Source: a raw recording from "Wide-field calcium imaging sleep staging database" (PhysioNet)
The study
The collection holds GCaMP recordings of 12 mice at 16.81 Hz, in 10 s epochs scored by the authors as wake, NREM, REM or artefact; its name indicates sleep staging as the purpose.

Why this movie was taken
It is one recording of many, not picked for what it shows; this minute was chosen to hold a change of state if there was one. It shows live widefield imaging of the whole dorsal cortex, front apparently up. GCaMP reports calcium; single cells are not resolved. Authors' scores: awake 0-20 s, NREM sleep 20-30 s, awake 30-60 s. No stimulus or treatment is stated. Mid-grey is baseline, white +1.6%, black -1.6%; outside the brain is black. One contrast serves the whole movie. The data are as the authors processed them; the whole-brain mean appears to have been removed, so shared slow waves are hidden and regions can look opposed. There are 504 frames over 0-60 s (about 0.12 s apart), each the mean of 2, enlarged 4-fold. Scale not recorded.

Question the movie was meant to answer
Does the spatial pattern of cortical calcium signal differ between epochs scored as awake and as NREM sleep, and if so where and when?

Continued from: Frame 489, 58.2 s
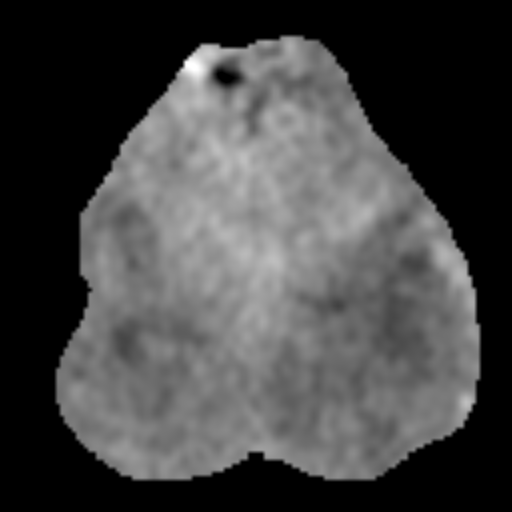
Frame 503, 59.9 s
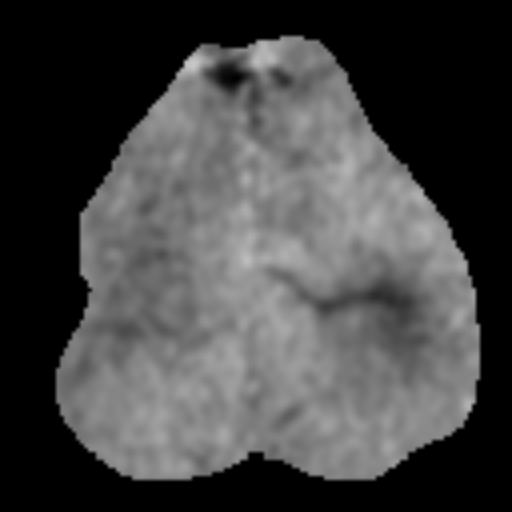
The cortex, scored awake, replaces its broad medial excess with a paired low state in lateral somatosensory and neighbouring parietal cortex. By 58.4 s these areas are low on both sides, stronger in one hemisphere, while visual cortex recovers. Lateral motor areas rise briefly on both sides at 58.8 s; the lows deepen by 59.0 s and then weaken, leaving only one clear by 59.9 s. Neurons in matching areas firing less together, through callosal or thalamic coupling, would fit, perhaps as whisker or forelimb input wanes.

Within the remaining low, a curved vessel running toward the midline, already dark before the 56.9 s burst peaked, darkens and sharpens further from 59.3 s. Its counterpart in the other hemisphere is also dark but does not deepen, and the sinus turns faintly bright in places by 59.9 s. The shared darkening fits a hidden whole-brain rise or more blood; the extra, one-sided part suggests local blood filling, which may deepen the low around it.

Across this minute, scored NREM favours low sensorimotor and higher posterior signal, but scored wake repeats that split; one 10 s epoch cannot establish a state difference.

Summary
The mouse's dorsal cortex works as paired areas coupled by callosal and thalamic connections. GCaMP reports their summed calcium, here relative to a removed whole-brain mean. In scored wake, both frontal motor areas rose at 0.4 s, sensorimotor areas burst at about 1.3 s and 3.3-7 s, and activity then moved from frontal motor to parietal and visual cortex (11.1-14.6 s). From about 13 s, still scored awake, posterior cortex stayed above sensorimotor cortex almost without a break until about 30 s, with a sharp split at 19.5-20.0 s. Scored NREM held the strongest part, most deeply at 24.8-27.1 s, before fading from about 27.5 s. Sensorimotor neurons firing less together would fit; blood volume may add to the dimming.

After the score returned to wake, similar splits recurred (33.6-34.7, 44.5-45.1 s), with brief activations at 37.0, 37.8 and 42.9-44.4 s. From about 49 s, medial sensorimotor bursts returned, peaking near 50 and 57 s, and the minute ended with lateral somatosensory-parietal lows. Drowsiness around the NREM epoch is plausible but unproven. Changing vessel contrast and frontal-pole reversals suggest residual blood signal or movement.

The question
The movie answers this partly. Scored NREM favoured low sensorimotor and higher parietal-visual signal in both hemispheres: posterior minus frontal-sensorimotor signal averaged +1.0%, against -0.5, +0.5, +0.2, +0.2 and -0.4% in the five wake epochs. The difference lay in slow changes: regional fluctuations at 0.5-4 Hz were no larger in NREM than in wake, whereas those below 0.5 Hz were, although shared slow waves are hidden. This fits reports that sensorimotor cortex is more active in waking and that NREM alternates between this pattern and its opposite (PMC9653484). However, scored wake also produced the split (16.3, 19.5-20.0, 33.6-34.7, 44.5-45.1 s), and it began about 7 s before the score changed and faded before 30 s. Among three other recordings of this mouse, the NREM epoch stood out in one (Ms5_fc1) but not in two (Ms5_fc2, Ms5_fc8). The pattern therefore does not identify state, and sleep onset cannot be timed.

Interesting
1. Sensorimotor cortex repeatedly fell in both hemispheres during scored wake (17.7, 19.5-20.0, 34.6, 44.9 s), much as in NREM. This could be brief sleep-like silence or drowsiness within 10 s wake epochs, or motor quiet. Confidence: high for the pattern, low for the cause. Test: record EEG, muscle tone and pupil, score in finer steps and restore the whole-brain mean.

2. Activity often passed from front to back (0.4-1.3, 11.1-14.6, 31.4-33.6 s), but spread forward at 50.0-50.6 s, and the low zone moved forward at 19.2-19.6 s. Flexible corticocortical propagation or different behaviours could explain this. Confidence: moderate for the sequences, low for propagation. Test: measure regional lags across many epochs with video, then silence the leading area.

3. Veins crossing the cortex brightened and darkened together in both hemispheres, following the front-back balance closely (correlation 0.93, rising to 0.96 with a lag of about 0.6 s); the sinus did not. A blood-volume response or a hidden whole-brain change that accompanies the regional shift could do this. Confidence: high for the coupling, low for its cause. Test: add haemoglobin reflectance imaging and restore the whole-brain mean.

